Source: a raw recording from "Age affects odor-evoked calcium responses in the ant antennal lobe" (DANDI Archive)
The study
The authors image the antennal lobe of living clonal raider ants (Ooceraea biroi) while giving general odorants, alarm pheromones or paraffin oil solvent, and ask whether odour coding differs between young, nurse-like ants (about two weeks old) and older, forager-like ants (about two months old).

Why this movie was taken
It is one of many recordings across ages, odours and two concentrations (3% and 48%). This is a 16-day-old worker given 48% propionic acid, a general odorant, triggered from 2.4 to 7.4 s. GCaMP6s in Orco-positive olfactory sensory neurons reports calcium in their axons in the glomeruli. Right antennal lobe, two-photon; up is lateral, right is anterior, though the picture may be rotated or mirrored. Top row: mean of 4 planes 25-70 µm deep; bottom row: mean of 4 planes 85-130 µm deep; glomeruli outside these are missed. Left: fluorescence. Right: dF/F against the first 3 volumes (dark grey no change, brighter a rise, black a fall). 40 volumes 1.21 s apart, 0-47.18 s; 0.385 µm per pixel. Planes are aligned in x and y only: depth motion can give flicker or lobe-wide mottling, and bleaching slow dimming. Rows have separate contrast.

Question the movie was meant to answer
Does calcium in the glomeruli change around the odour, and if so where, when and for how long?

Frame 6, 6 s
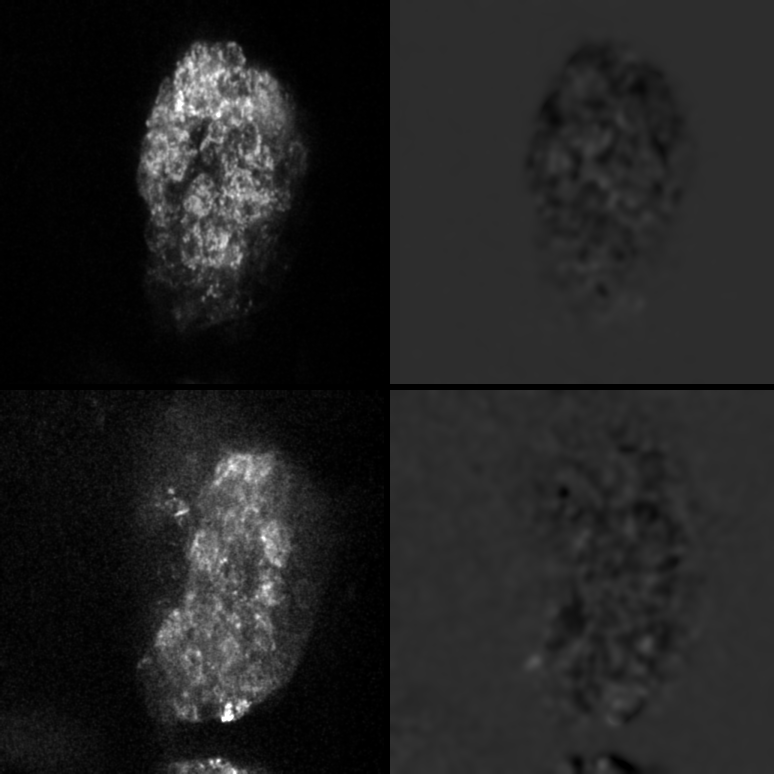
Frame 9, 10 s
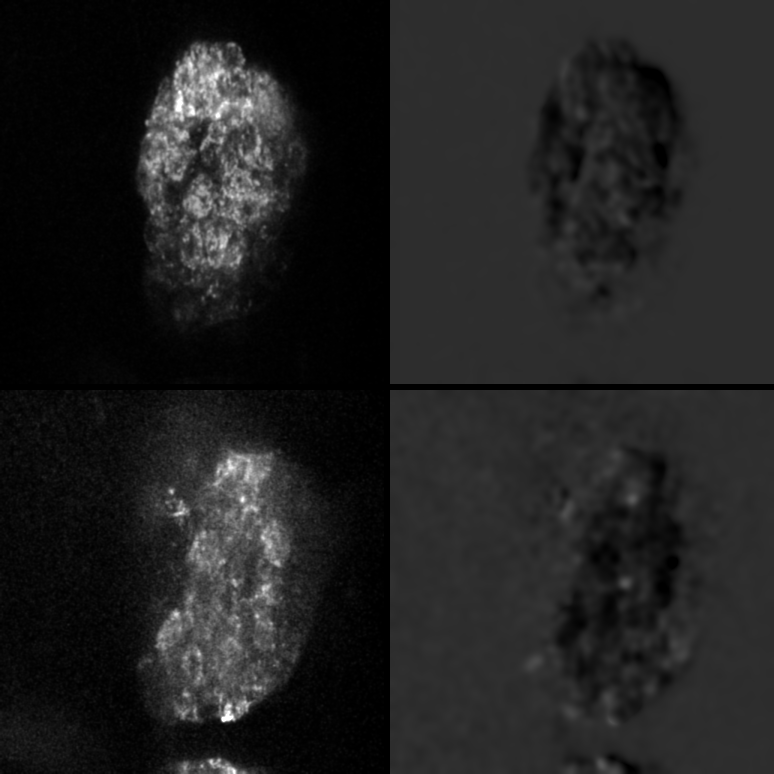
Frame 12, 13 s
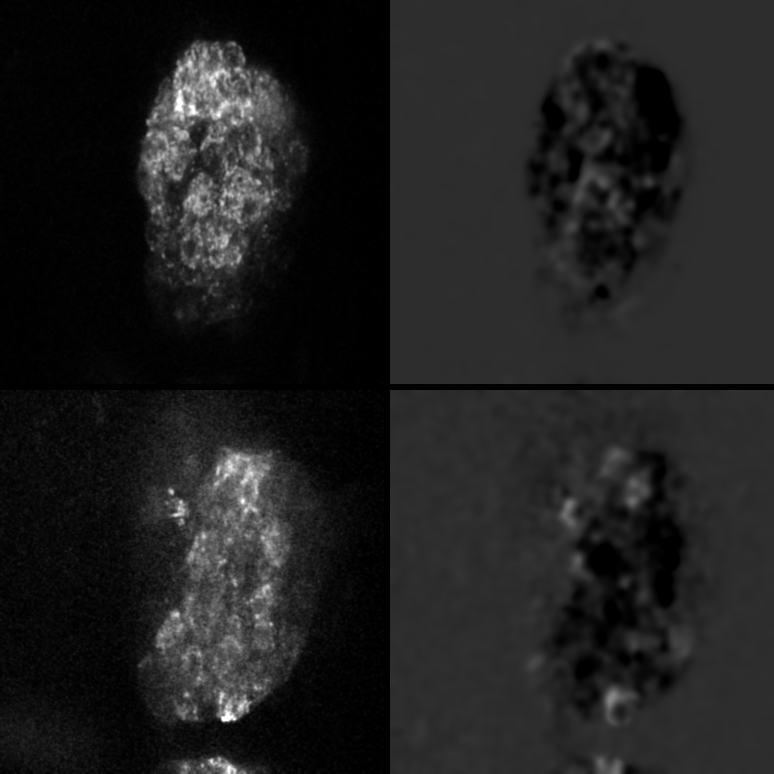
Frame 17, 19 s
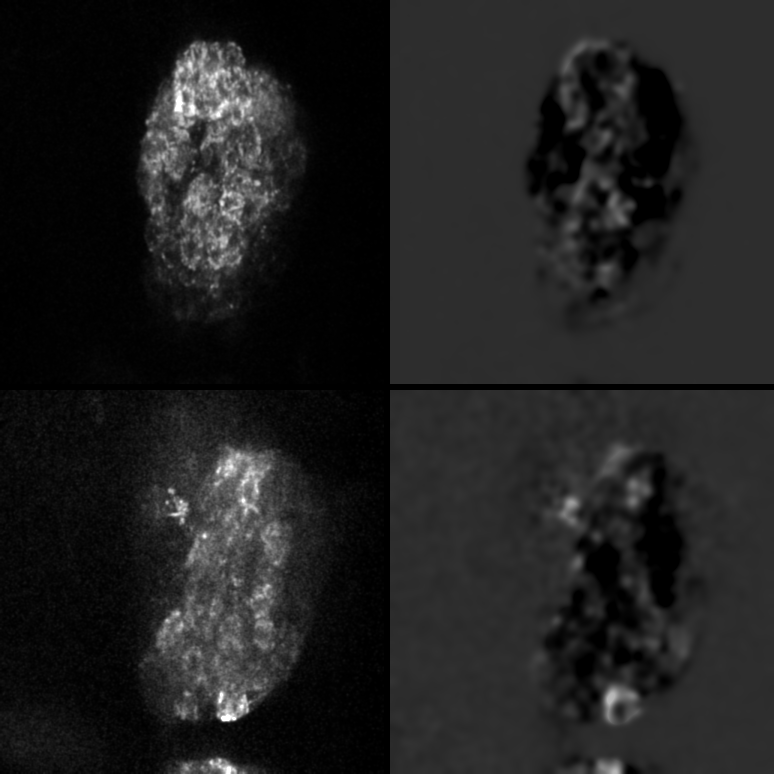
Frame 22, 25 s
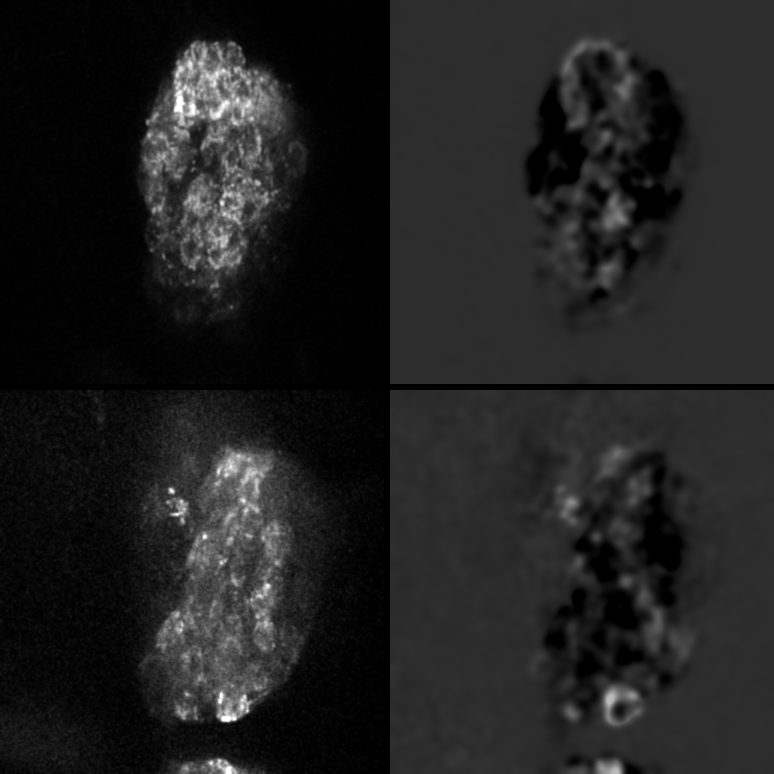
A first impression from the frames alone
Propionic acid is followed by a broad, reversible fall in the GCaMP6s signal of Orco-positive axons, with no convincing glomerular rise. Seen: the fall starts at 6 s, about 3.6 s after the trigger, while shallow outlines are nearly unchanged. It reaches about 40% below rest in the anterolateral glomeruli, which return to rest by 36-38 s. A general odorant would be expected to raise calcium in some glomeruli, as ethanol does in this ant's lateral glomeruli. The notes report the same map in this ant's repeat and a similar time course in two other ants. Established: odours can silence spontaneously active sensory neurons in flies, and short-chain acids can enter cells and acidify the cytosol, which dims green sensors. Inference: either inverse agonism at many receptors, block of Orco channels by acid, or sensor acidification. The first two would mean that strong acid lowers the resting drive to the lobe.

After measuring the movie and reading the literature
Concentrated acid odour dims ant smell-neuron axons
After a five-second puff of concentrated propionic acid, the calcium sensor dims across about two thirds of the measured area of young ants' smell-neuron axons in four of four recordings from three ants, but only part of the area recovers within the recording and the cause is untested.

What cannot be tested here comes first: there is no solvent trial, weak-acid trial, pH sensor or calcium-insensitive protein, and depth movement cannot be measured. The cause is therefore open.

What is seen is a broad dimming. Dividing both slabs into tiles without choosing glomeruli, 171 of 252 tiles in four of four strong-acid movies (three young ants) fall by more than 15% at 13-19 s, against 14 of 68 with ethanol in the same ant and 2 of 37 with a weak pheromone in an older ant. In this movie the shallow mean dips to about 0.81 near 17 s, and anterolateral glomeruli fall to 0.61 and return to 0.98 by 36 s. The same ant's repeat has the same map, r=0.79 and 0.75, above every displaced control.

Several measurements narrow the first reader's account. Reversal is regional: 49 of 252 acid tiles fall and regain at least 0.10, though 0 of 105 do in the two other movies. Ant 2 does not recover. Ethanol also dims the anterolateral glomeruli to 0.82 by 17 s, leaving an acid excess near 20-25%, and the deep slab ends no dimmer than with ethanol. Rises are sparse: 3 of 252 tiles, although a small deep medial spot brightens by 32% and 45% in this ant's two trials and not with ethanol.

Movement is not excluded. Each row averages four planes, so depth shifts can mix layers. In the anterolateral glomeruli the fine texture survives the fall (0.95-0.98), but only 72 of 171 falling tiles keep correlation above 0.9, and falling tiles lose more texture than with ethanol. Against movement as the main cause, both slabs dim together, and the pheromone movie loses as much texture without dimming.

A real calcium fall is favoured, at about 60%. It could arise at the antenna, as receptor inhibition does in flies, or in the lobe by presynaptic inhibition from acid-sensing neurons that lack Orco and are unlabelled. In fly antennae acetic acid raises chloride in Orco-line neurons without a significant calcium response. Sensor acidification stays a serious rival, at about 25%.

The nearest paper is the source itself: 'a very small negative deflection' in two glomeruli of young ants. What remains new is the extent and size, which its maximum projections and +0.2 threshold would understate; its figures could not be seen. Calcium decreases are known in another ant's projection neurons. Solvent and 3% trials in the archive, plus a calcium-insensitive green protein, would decide.

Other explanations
1. Acidification dims the sensor without a calcium change (about 25%). For: permeant weak acid at 48%, slow and broad. Against: uneven fall, a few small spots brighten, and axons lie far from the exposed antenna (inference). Not tested.
2. Stimulus-locked depth movement as the main cause (about 11%). For: falling acid tiles have texture r 0.84-0.92 against 0.95-0.97 with ethanol, and only 72/171 stay above 0.9; a movement evoked by acid could repeat its map. Against: both slabs dim together in 4 of 4; texture survives where the reversible fall is strongest (0.95-0.98); pheromone movie with equal texture loss shows no fall. Depth movement was not measured.
3. Bleaching or drift as the main cause (about 4%), though a real contributor. For: ethanol ends at 0.853 and 0.847. Against: acid shallow slab falls faster, then partly regains.
4. Air flow or solvent (low). Against: neither other-odour movie has the trough; the paper checked for constant baseline with paraffin oil. Not tested directly.

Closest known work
Nearest, PMC11265976 (opened): same dataset; very small negative deflection in two focal glomeruli of young ants, plus G4 activation. Left as new: extent (171/252 tiles in 4 of 4 movies), size, and partial regain.
PMC6957311 (opened): Drosophila; acetic acid gives a strong chloride increase at the antennal tip without significant calcium response in Orco-line neurons, and activates coeloconic neurons not labelled by that line. Same idea of short-chain acid inhibiting Orco neurons; differs in species, acid, sensor and site.
PMC5676773 (opened): Drosophila; inhibitory odours close constitutively active receptors and lower glomerular GCaMP6m. Same sign and cell class; no acid case in passages read.
PMC2841603 (opened): Camponotus; 12% of responses were calcium decreases, usually slower than rises. Differs: projection neurons, no acids.
PMC13733831 (opened, short, no matching passage): spontaneous activity in developing ant sensory neurons.
PMC4994068 (search abstract only): presynaptic GABA receptors on fly sensory terminals; bears on route (ii).
Hart et al. 2023, same transgenic line, could not be opened, so prior report there is not excluded.

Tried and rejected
Duplicate frames: none. Clipping: 0.2-0.3% here. In-plane drift: at most 0.8 px. Laser or optical loss: off-lobe background stays at 0.93-1.04 in this movie while the lobe dims unevenly. Bleaching alone: rejected for the shallow slab, likely for much of the late deep decline. Positive control: the same code finds ethanol's lateral rise, 1.30 at 8.5 s. My earlier claim that preserved texture rules out movement was narrowed after the tile test. Projection and averaging: each row is a mean of 4 planes spaced 15 µm, so depth movement can mix bright and dim layers and could produce part of the fall; dF/F normalisation is not the cause, because the fall was measured in the fluorescence panel. The whole recording is used, but 47 s is too short to show full recovery. ROIs in ants 2 and 3 were hand-placed on change maps (circular for existence of rises); the tile counts were not. The pheromone control differs in age, dose and odour.

